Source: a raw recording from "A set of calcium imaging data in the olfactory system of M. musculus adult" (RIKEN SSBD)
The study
In vivo two-photon GCaMP imaging of the adult mouse olfactory system, covering sensory neuron cell bodies, their axon terminals in glomeruli, and mitral/tufted cells. Activity is compared during nasal airflow and during odors.

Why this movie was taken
It is one trial of a series in which one field (posterior2) is filmed at several airflow rates with repeated trials, so that rates can be compared. This is rate 50 (probably mL/min), trial 4. GCaMP (variant not recorded), brighter when calcium rises, is imaged in mitral/tufted cell dendrites in glomeruli. Both panels show the same 509 x 509 µm field, 1.99 µm per pixel. Left: fluorescence in gray, fixed contrast, lightly smoothed. Right: dF/F against the mean of 0-9 s, 4 µm blur; black no change, red +30%, yellow +80%, white +150% or more, blue -25%, cyan -50%. There are 104 frames, 0.429 s apart (3-frame running mean), from 0.0 to 44.2 s of a 45 s recording. Airflow times are not recorded; onset near 13 s is only inferred from sampled trials of the series, and the end is unknown. No motion or bleaching correction; detector offset not subtracted. Sniffs are not resolved, and fast flicker or banding may be aliasing.

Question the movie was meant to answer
Does dendritic calcium in the glomeruli change during airflow at this rate and, if so, where, when and in which direction?

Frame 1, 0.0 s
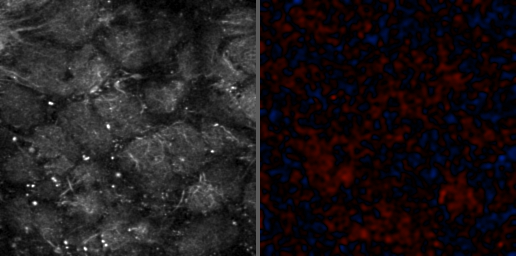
Each rounded patch of neuropil, separated from its neighbours by darker gaps, is probably a glomerulus of the olfactory bulb, where mitral and tufted cells branch their apical dendrites into tufts. GCaMP fills those dendrites, so some thicker processes can be followed running between glomeruli or curling within them. From other work, sensory neurons expressing one receptor type converge on a glomerulus and excite its tufts with glutamate, while periglomerular and short-axon cells inhibit both the incoming terminals and the tufts. Calcium in a tuft therefore reports the balance of the two. Many sensory neurons also respond to mechanical force, so airflow alone can drive some glomeruli and, through lateral inhibition, might suppress others. This trial tests that balance at one flow rate.

The bulb is now in its resting state, well before the inferred airflow onset. Most glomeruli sit close to their own baseline, with only noise-like patches, but a cluster left of centre and a compact, fibre-rich glomerulus on the opposite side are weakly raised across glomerulus-sized areas. Because baseline is the 0–9 s mean, those tufts are slightly more active than their early average, probably from spontaneous or breathing-linked input, though bleaching or slight tissue movement could contribute.

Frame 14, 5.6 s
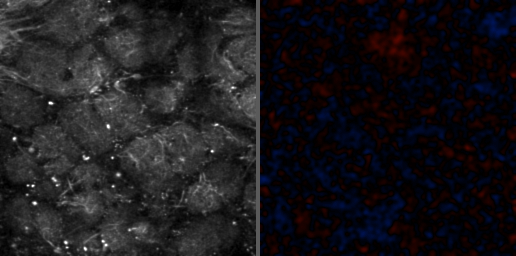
The bulb is still at rest. Individual glomeruli fluctuate weakly and out of step, with no shift that persists. The two raised areas of the opening frame fade within about a second. Faint rises then appear elsewhere: in tufts left of centre, in the large fibre-rich glomeruli right of centre, in a central glomerulus near 4.7 s, and now in an upper one. A glomerulus near the lower edge, slightly raised at the start, now dips below its mean.

Because the central rise fills much of one glomerulus, it probably reflects tufts there sharing a brief excitatory input, since sister mitral and tufted cells are known to be coupled through gap junctions and glutamate spillover. Breathing-locked input, aliased by slow sampling, could produce the same wandering pattern. The quick fading argues against bleaching as the main cause of the opening rises. These fluctuations, mostly well under 30%, set the background an airflow response must exceed.

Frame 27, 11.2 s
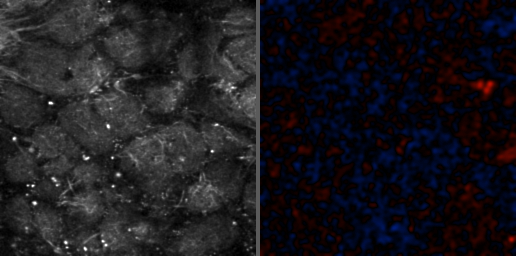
The resting bulb produces its strongest local event so far. A compact patch of dendrite, roughly 40 µm across and beside the bright fibres near the right edge, begins to rise at about 9.4 s, peaks near 40% at 10.3 s and is already falling. It is smaller than most glomeruli here, and its granular processes brighten in place, so a burst in one tuft or part of one is more likely than tissue movement. With no other strong rise and the inferred onset still ahead, it is probably spontaneous or breathing-linked rather than an airflow response.

Near the lower edge, another small tuft falls about 15-20% below its mean from 7.3 to 10.3 s, then largely recovers. It was brighter earlier, so this may be calcium decaying after activity that raised its baseline; inhibition is also possible. A left-of-centre glomerulus dips weakly around 7-9 s. Small tufts can therefore exceed the earlier sub-30% background unprompted, so an airflow response must be judged by persistence and timing too.

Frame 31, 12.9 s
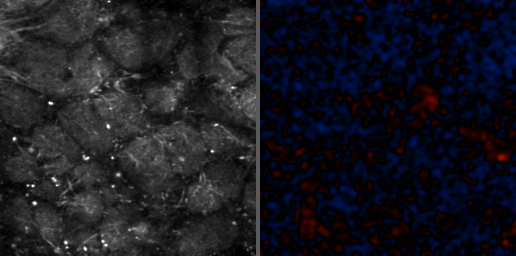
The local burst near the right edge ends: that dendritic patch is close to baseline by 11.6 s, about 1.3 s after its peak. Such a decay fits calcium clearance and GCaMP unbinding after a brief burst, rather than sustained drive.

Only faint activity then moves among other glomeruli. A few processes in the compact glomerulus right of centre reach about 10-14% by 12.9 s, while most of that glomerulus stays near its mean. A lower-left glomerulus follows weakly from 12.4 s, and a small group of processes at the right edge, already raised at 11.2 s, stays about 15% up. The fibre-rich glomerulus at lower right gains only about 4%, around 11.6-12.0 s.

These rises are staggered and no larger than the resting flicker, so they are probably spontaneous or breathing-linked; early airflow drive cannot be excluded. Upper glomeruli sit 2-3% below their mean together, which could be weak inhibition, but bleaching or a small focal shift would look the same.

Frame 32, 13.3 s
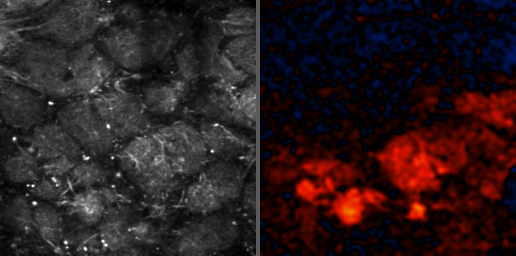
Mitral and tufted cells across the lower half of this field are now excited together, within one frame of the inferred airflow onset. A large fibre-rich glomerulus just right of centre rises through most of its area, by about 16% on average and up to 35% in places. A lower-left glomerulus and a small patch below the large one reach about 30-50%, while tufts near the right edge rise about 15%. Fibres brighten in place, so calcium entry explains this better than tissue movement.

Such breadth and synchrony, absent from the resting flicker, suggest a shared drive, probably airflow-activated sensory neurons releasing glutamate. A chance inhalation is unlikely, because the same glomeruli begin to rise in this same frame in three other trials at this rate.

Upper glomeruli stay near or slightly below baseline, but this is probably not inhibition. In one of those other trials they rise in this frame too, and the edge between responding and silent tissue lies at a different height, as expected if a downward scan sampled them before onset.

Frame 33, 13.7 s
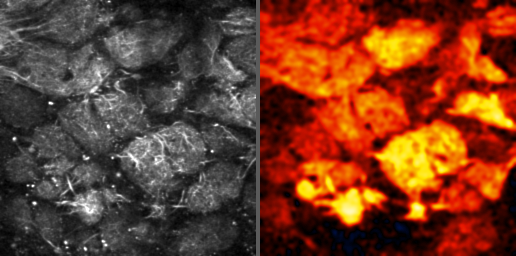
Airflow-timed excitation now recruits most glomeruli in the field. The upper glomeruli, flat 0.43 s ago, rise by about 25-50%, and one by about 60-80%, so their earlier silence was not lasting inhibition. The rise had begun only in the lower field, which fits an onset partway through a downward scan: in other trials at this rate the boundary falls at other heights, yet this frame shows the same glomeruli active.

The large fibre-rich glomerulus grows about fourfold, to an average near 65% and 90-100% in places, and the lower-left one exceeds 100% at its core. Whole tufts brighten up to their glomerular borders while gaps stay dark, so calcium is probably entering dendrites throughout each glomerulus, driven by sensory glutamate and spread among sister cells.

Recruitment is uneven: a left-edge glomerulus rises only about 7% and the compact one right of centre about 20%, while neuropil near the lower edge stays at or slightly below baseline. Weak mechanical sensitivity or local inhibition could explain this; in other work, airflow drove about half of glomeruli, with amplitudes that differed between them (PMC13116878).

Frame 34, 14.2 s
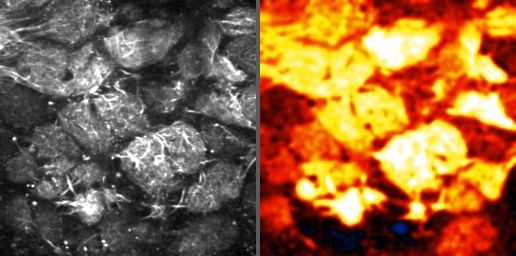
Airflow-timed excitation is still building in nearly every glomerulus already recruited. The upper glomerulus, the elongated one near the right edge, the large fibre-rich one and the lower-left one now reach about 120-150% or more, while most upper-left and central tufts reach 60-100%. Much the same glomeruli lead as at 13.7 s, suggesting each keeps its own gain, probably set by the mechanical sensitivity of its receptor neurons and by local inhibition. The three-frame averaging stretches a sudden rise, so the real calcium entry may be steeper than this steady climb.

The gaps now rise weakly too, probably from out-of-focus dendrites and scattered light. Some glomeruli remain weak: the left-edge one and one near the upper right edge reach only about 15%, and most of the compact one right of centre about 30%, so the drive is still uneven.

Near the lower edge, one small patch falls to about 10% below baseline as its neighbours climb. Inhibition by periglomerular or short-axon cells, acting on the sensory terminals or on the tuft, could cause this, but a dip in the same patch also occurred before airflow.

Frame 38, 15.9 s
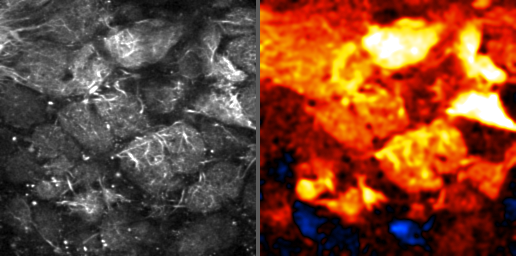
The shared excitation peaks at about 14.6 s, then splits into brief and longer responses. The upper-left, central and large fibre-rich glomeruli fall from roughly 125-150% or more to about 50-60% by 15.9 s, and the lower-left tufts decline too. The elongated glomerulus near the right edge stays at or above 150%, the upper one falls only a little, and a weak one near the upper right edge rises late, to about 35%. The indicator's own decay is probably similar throughout, so this divergence suggests differences in sensory drive or inhibition. Adaptation of receptor neurons, or feedback inhibition of their terminals, could end the brief responses even if air still flows; airflow may also have stopped.

Two tufts near the lower edge fall below baseline while their neighbours are excited: one to about 20-25%, the other, at lower left, to about 10%. Both dip in the same place at the same time in three other trials at this rate, so this is a repeatable suppression timed to airflow rather than chance fluctuation. Lateral inhibition could cause it, but so could loss of ongoing sensory glutamate; in other work, suppressed mitral and tufted calcium was nearly always matched by reduced glutamate (PMC8059884).

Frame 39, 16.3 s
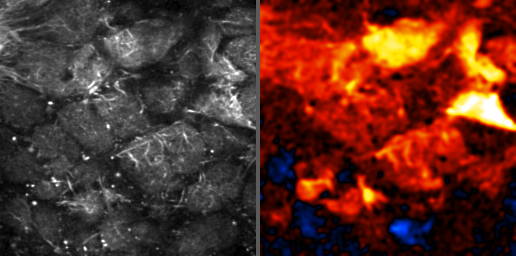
Mitral and tufted cells across most of the field are now losing dendritic calcium together. The upper-left, central and large fibre-rich glomeruli fall by roughly half in one frame, to about 20-35%. Such a rapid, shared drop suggests that excitatory drive has largely been withdrawn, leaving calcium clearance and indicator unbinding to set the pace. In a trial at rate 200 many of these same tufts stay raised for seconds beyond this moment, so if airflow lasts equally long at both rates, adaptation or terminal inhibition is likelier here than airflow ending.

The upper glomerulus also drops, from about 125% to 75%, so its response was delayed in decay rather than truly sustained. The elongated glomerulus near the right edge still holds about 130% and shrinks only at its margins, although values beyond the display limit could hide an earlier decline. In the fibre-rich glomerulus, thick dendrites fall alongside the finer neuropil but stay brighter.

Near the lower edge, the more strongly suppressed tuft stays about 20-25% below baseline while its left neighbour begins to recover. A weak dip spreads at the left edge. Suppression may therefore outlast excitation locally.

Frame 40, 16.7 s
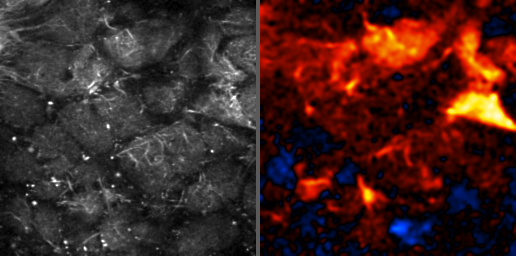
Excitation now drains almost completely from the fine neuropil of the central and large fibre-rich glomeruli, which falls to about 10%. The brightest thick dendrites in the fibre-rich glomerulus still hold about 30%. Thin tuft branches, with more membrane per volume, probably clear calcium faster, though neuropil signal mixed from several cells and depths could also blur the comparison. A compact structure with tapering processes below and left of it stays brighter, at about 80%; it may be a juxtaglomerular cell body or a thick dendritic branch point that is still driven or slow to clear.

The upper glomerulus falls to roughly 40-60%, and the elongated one near the right edge at last dims clearly, to about 90-120%, so it too follows a delayed decay.

Weak dips widen on the left and appear in a lower-right glomerulus, while the lower-edge tuft stays about 20-25% below baseline. Lingering inhibition or post-excitation undershoot could explain the new dips. Because the same glomeruli dip in three other trials at this rate, random focal drift is an unlikely cause, although movement locked to airflow is not excluded.

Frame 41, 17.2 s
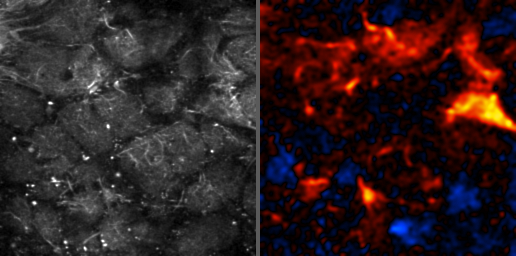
Most glomeruli have now returned to rest, leaving calcium in a few slow tufts and in thick dendrites. The central glomerulus and the fine neuropil of the large fibre-rich one are near baseline, with small negative flecks no larger than noise. The upper glomerulus falls to about 20%, losing half its remaining signal, while the one near the right edge loses about a third and still holds 60-80%. This slower fractional decay suggests residual sensory drive or slower calcium clearance there.

In the upper-left and upper glomeruli, single processes now stand out as the surrounding neuropil fades, extending the thick-dendrite pattern beyond the fibre-rich glomerulus. The compact structure below that glomerulus barely dims, at about 70%.

The dips on the left, at lower right and at the lower edge persist in the same places, and one near the upper right corner widens. Such stable, local borders, repeated in other trials at this rate, favour lingering inhibition, lost sensory input or undershoot over noise.

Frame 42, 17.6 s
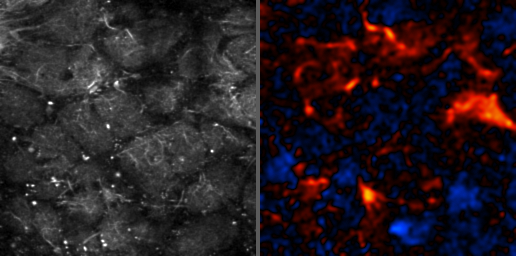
Mitral and tufted tufts that responded early now settle at or just below rest, while the last strongly excited glomerulus drains. The central glomeruli average only 1-2% below their mean, although the lower-right fibre-rich glomerulus, strongly excited at 14.6 s, is now about 12% below. Lingering feedback inhibition or an afterhyperpolarisation that lowers resting calcium entry could cause this undershoot. In a trial at rate 200 that glomerulus is still raised at this time, so its undershoot seems to follow the end of excitation rather than a fixed moment of tissue movement.

The glomerulus near the right edge falls to about 30-50%, losing a larger fraction than in the previous interval. Any residual drive I proposed there has therefore probably weakened, making slow clearance alone less likely.

In the upper glomerulus, neuropil drops to about 10% while one thick process keeps about 50%; a curved process in the upper-left glomerulus also persists. The compact structure below the fibre-rich glomerulus dims only slightly. These support slower calcium clearance in thicker compartments. The deeper lower-edge dip stays about 20-25% below baseline.

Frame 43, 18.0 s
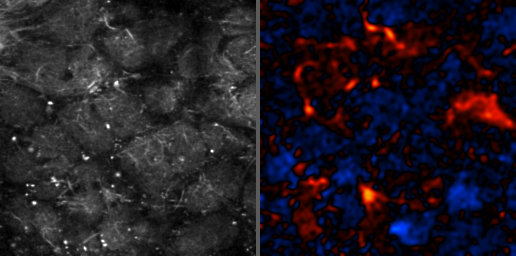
Excitation is now confined to the right-edge glomerulus and a few isolated processes, as most tufts settle at or slightly below rest. The right-edge glomerulus falls to about 20-30%, fading across its whole area, which fits calcium clearance after drive has weakened. The central glomeruli and the fine neuropil of the large fibre-rich one lie only 1-2% below their mean.

Thick dendrites in that glomerulus have also nearly reached baseline, whereas the process in the upper glomerulus, the curved one at upper left and the compact structure barely dim. Slow clearance in thick compartments, as I proposed, therefore cannot be the whole explanation. These processes may belong to cells still firing, or a small focal shift may have brought bright fibres into the plane.

A lower-left glomerulus rises weakly, to about 10%, reversing a dip of about 10% at 15-16 s; this is still close to resting flicker. The dips at lower right and the lower edge persist with the same borders, as they do in other trials at this rate, which favours a repeatable suppression over random drift.

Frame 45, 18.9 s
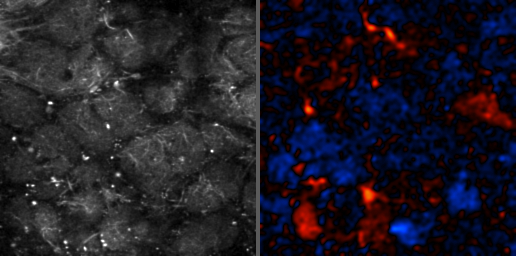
Mitral and tufted cells in a lower-left glomerulus change from suppression to excitation while the rest of the field finishes relaxing. This tuft lay about 10% below baseline at 15-16 s, when most others were excited; it has since climbed steadily through baseline, to about 10% at 18.0 s and 20-25% now, filling a compact area. A weaker rise spreads below the compact structure. Three other trials at this rate show the same tuft rising at the same time, so this is a delayed airflow-linked response rather than spontaneous or breathing-linked input. It may be released from inhibition, or receive late excitation; one trial at rate 100 rises only weakly at this stage, and one at 200 stays suppressed, which fits a balance tipped by flow.

The right-edge glomerulus fades to about 10-20%, and the last upper neuropil nears baseline. The curved upper-left process also drains, which fits delayed calcium clearance there better than a lasting focal shift. The upper thick process still holds about 45%, however, so its persistence remains unexplained.

Left of centre, a dip of about 8% spreads through neighbouring tufts, again as in the other trials, probably as undershoot or inhibition. The lower-right and lower-edge dips persist.

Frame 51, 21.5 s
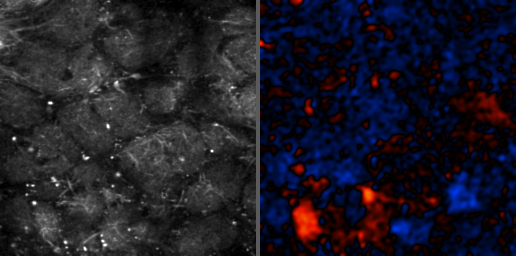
Mitral and tufted dendrites in the lower-left glomerulus keep gaining calcium, from about 20-25% to about 30-40% by 20.6-21.0 s, then hold. Their fibres brighten in place within a fixed tuft border, so this is probably real calcium entry. The rise outlives the resting bursts, and the same plateau appears in three other trials at this rate but is nearly absent in single trials at rates 100 and 200. That points to a delayed airflow-linked response, perhaps late excitation or partial release from inhibition that stronger flow would prevent.

The airflow-timed response meanwhile finishes draining. The upper thick process finally falls from about 45% to 10-15%, with its outer ends fading first, which favours delayed calcium clearance or waning firing over a lasting focal shift. The right-edge glomerulus sinks to about 6%, while the compact structure still holds about 50%.

The lower-edge dip shrinks to about 16% below baseline, as expected if suppression is easing, whereas the lower-right dip persists near 14%. A broad dip of about 5% remains across central tufts, where undershoot, bleaching or drift are all possible.

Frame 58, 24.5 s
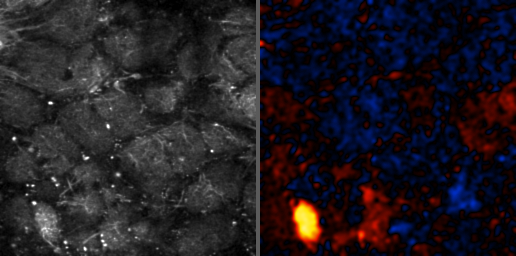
Mitral and tufted cells in the lower-left glomerulus enter a second, steeper phase of excitation, probably triggered by the end of airflow. Dendritic calcium holds near 35-40% until about 23.2 s, then climbs to roughly 85-100% by 24.5 s, filling the tuft within the same sharp borders. The same step comes within half a second of this time in three other trials at rate 50 and in single trials at 100 and 200. At rate 200, excitation sustained elsewhere in the field collapses at this moment, so air probably stops near 23 s. The tuft may be released from inhibition, rebound, or receive sensory input evoked by the change in flow.

Other tufts begin to move weakly with it. The left-edge glomerulus and the right-edge tuft rise by a few percent, the compact glomerulus right of centre follows faintly, and several left-side tufts that were 5-10% below baseline recover. These are not the glomeruli that dominated at 13.7 s, so airflow ending appears to engage a different set from airflow beginning.

The compact structure finally drops to about 25-30%, favouring slow relaxation. The lower-edge dip shrinks from about 19% to 11%, consistent with suppression that lasts as long as the airflow and then fades; the lower-right dip eases only slightly.

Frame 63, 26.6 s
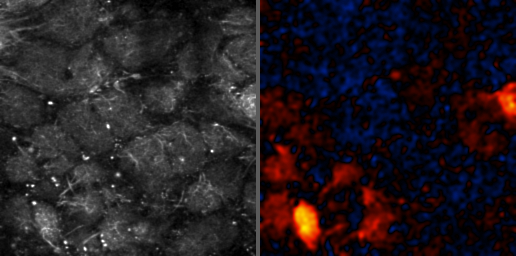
Excitation passes its peak in the lower-left glomerulus while weaker activity builds in several others. Lower-left tuft calcium peaks near 90-100% at 24.9-25.3 s, then eases to about 60-70% by 26.6 s. This is much slower than the collapse around 16 s, so its input is probably waning rather than stopping.

A compact patch of dendrite among the bright fibres at the right edge climbs from about 15% to 40-50%, while the neighbouring neuropil stays only weakly raised; two separately driven tufts fit better than one response spreading across that glomerulus. Left-side glomeruli and a small tuft above the lower-left cluster also rise, to about 10-15%, within stable borders.

These rises recur in the same glomeruli, at nearly the same times, in three other trials at this rate, so they are not separate spontaneous or breathing-linked inputs. They probably form a set of responses to airflow ending, with delays that differ between glomeruli; release from inhibition and renewed sensory input are both possible. The lower-edge and lower-right dips have almost disappeared, as expected if suppression has faded. Upper and central tufts stay about 3% low, where bleaching or drift could contribute.

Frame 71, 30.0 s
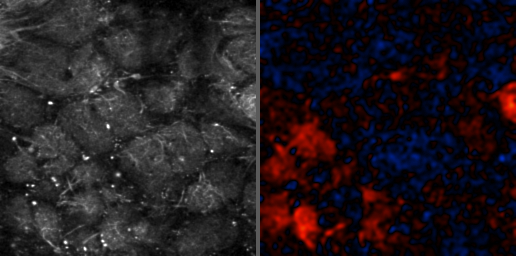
Activity is handing over between neighbouring glomeruli. Mitral and tufted tufts in the lower-left glomerulus drain from about 60-70% to about 25-30% over 3.4 s, far slower than the collapse after 15.9 s, so input is probably tapering. The right-edge patch also falls, to about 25-35%. Meanwhile a left-side glomerulus above them climbs from about 5% at 26.6 s to about 15% by 28.8 s and holds, filling its tuft to the border, as the small tuft to its lower right fades. Opposite changes this close together fit separately driven glomeruli. Because the same left-side rise follows airflow's probable end in three other trials at this rate, it is likely a slow after-response rather than spontaneous or breathing-linked input; mutual inhibition is possible but unproven.

The large fibre-rich glomerulus dips only about 3% from 28.8 s, too little to separate inhibition from a focal shift. The slight dip of 2-4% in upper and central tufts lifts by 27.9-28.8 s, then partly returns in the upper field. Bleaching cannot reverse, so it cannot be the main cause I allowed for earlier; changing tonic input or tissue movement fits better.

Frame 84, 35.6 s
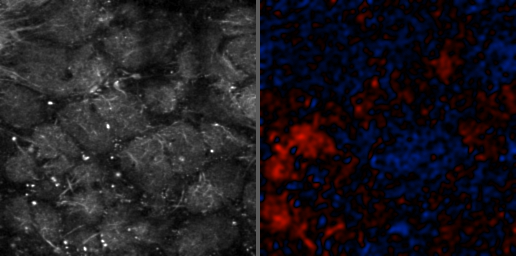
Mitral and tufted tufts in the lower-left glomerulus finally return almost to rest, completing a response that began near 18 s. Their calcium falls from about 25-30% to about 5% over 5.6 s, far slower than the collapse after 15.9 s, so excitatory input probably tapered off. The right-edge patch also drains, mostly by 33.9 s.

A left-side glomerulus instead holds about 15% until 33 s, weakens to about 8% by 34.3 s, then recovers to 15% by 35.6 s within the same border. The tuft at the far lower left also stays raised, at about 10-15%. Their slow elevation recurs in other trials at this rate, so it is probably a lingering after-response to the airflow; the faster ups and downs on top of it may be local, breathing-related input.

The fibre-rich glomerulus loses its slight dip around 31-32.6 s, then regains it, at about 4%, after the left-side tuft weakens. The change is too small and the timing too loose to show that these tufts inhibit it; changing tonic input or focal movement remains possible.

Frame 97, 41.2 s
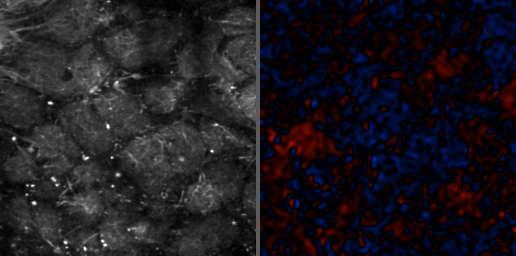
The bulb is back to small, local fluctuations, with no second field-wide response. Tufts in the compact, fibre-rich lower-right glomerulus gain calcium by 37.3 s, peak near 12% around 37.8-38.6 s and mostly fade by 40.3 s, while right-edge tufts rise weakly around 37.3 s and again at 41.2 s. The left-side glomerulus dips to about 8% at 37.3 s, recovers to about 12-15% by 38.6-39.1 s and weakens again at 40.3 s, always inside the same border. These unmatched rhythms fit separate spontaneous or breathing-linked inputs, though slow sampling could alias faster breathing activity.

A lower-left glomerulus that responded early and strongly at airflow onset slips about 7% below rest near 39.5 s, then recovers, perhaps through inhibition or reduced tonic input; the neighbouring late-responding tuft stays at its baseline. Near the lower edge, a dip of about 10% that began around 35 s disappears by 40.3 s. Like the dip before airflow, it is not aligned across other trials, so this tuft also fluctuates spontaneously; the deeper suppression after 14 s, which does repeat, is a separate, airflow-timed event.

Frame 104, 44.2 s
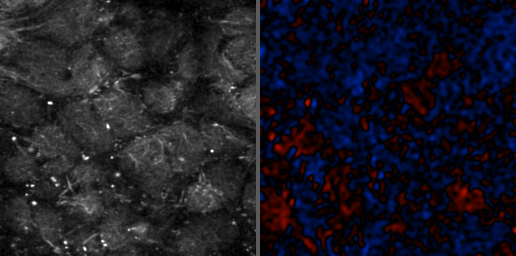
Mitral and tufted cells end the trial in resting-type activity, with small glomeruli fluctuating out of step. The left-side glomerulus cycles faster than before: near 10% at 41.2 s, close to baseline at 42.1 s, back to about 10% by 42.9-43.3 s, then fading by 44.2 s, always within one border. The fibre-rich lower-right glomerulus peaks near 10% at 41.6-42.1 s, as the left one fades, and weakens to 5% at 42.9 s as it returns. Mitral and tufted cells are known to follow breathing at different phases, so aliased breathing input could explain this alternation; with so few cycles, mutual inhibition is only a guess.

The far lower-left tuft rises to about 8%, while the early-responding lower-left glomerulus dips about 7% near 42.9 s. Upper tufts sink about 4% together; paired rises and dips flanking bright puncta fit a tissue displacement of about 1 µm, so inhibition is not needed. The strong, field-wide excitation near 13-16 s is the largest airflow-timed response, but not the only one: the suppression that began with it and the smaller, later rises near 24-27 s also keep their timing from trial to trial.

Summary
In each glomerulus, mitral and tufted cells gather sensory-neuron input in their dendritic tufts, while local interneurons can inhibit terminals and tufts, so dendritic calcium reports the balance. Until about 12.9 s, tufts fluctuated locally and out of step, mostly by less than 10%, with one burst near 40% at 10.3 s. From 13.3 s most glomeruli were excited together, peaking near 14.6 s at about 60-150% or more. Calcium then drained at different rates: most tufts neared rest by 17.2 s, while the right-edge glomerulus lasted a few seconds longer. Two lower-edge tufts instead fell below baseline, one by 20-25% until about 24 s. The other, at lower left, dipped about 10%, rose from about 17-18 s to a plateau of 30-40%, stepped up to 85-100% near 24.9 s and recovered by 35.6 s. Weaker rises followed at both edges after 24 s.

Three other trials at this rate repeat the excitation, dips and late rises in the same glomeruli at the same times, but not the fluctuations before onset. The tissue shifts sideways by less than 1 µm and isolated bright puncta keep their average brightness, so movement is not the main cause, though shifts locked to airflow may add to some processes.

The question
Yes: dendritic calcium rises strongly in most glomeruli, starting at 13.3 s, near the inferred airflow onset, and peaking near 14.6 s. The 13.7 s frame shows its breadth and unevenness: upper, right-edge, fibre-rich and lower-left tufts lead, while the left-edge glomerulus peaks at only about 20% and the compact right-of-centre one at about 50%. The 17.2 s frame shows the uneven decay. Direction differs too: a few tufts are suppressed, and some rise later, near 24 s.

The movie answers partly. No stimulus record proves the airflow times. In a trial at rate 200, excitation lasts until about 23-24 s, so air probably flows until then here as well, and the collapse near 16 s would be adaptation or inhibition rather than airflow ending. Whether suppressed tufts are inhibited or lose sensory glutamate cannot be told; in other work, suppressed calcium usually matched reduced glutamate (PMC8059884). One trial cannot establish rate dependence.

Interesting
1. The late lower-left tuft is suppressed first, then rises in two steps, the second probably when airflow ends. Its timing repeats across trials; its plateau is weak in one trial at rate 100 and absent in one at 200, where only the second step remains. Release from inhibition, rebound or an input evoked by airflow ending could explain it. Test: vary airflow duration, image glutamate on the tufts, and block local inhibition.

2. The right-edge glomerulus decays later than equally strong responders such as the fibre-rich one, in every trial at this rate. It may have longer sensory drive or weaker feedback inhibition. I am confident of the delay, less of the cause. Test: image sensory terminals and tufts together, block presynaptic GABA-B receptors, and vary airflow duration.

3. Some thick processes and one compact structure stay bright after the surrounding neuropil fades. Slow clearance or continued firing could explain this, but confidence is low, because some of these fibres seem to enter focus only transiently. Test: fast volumetric imaging with a calcium-insensitive second label and sparse GCaMP expression.

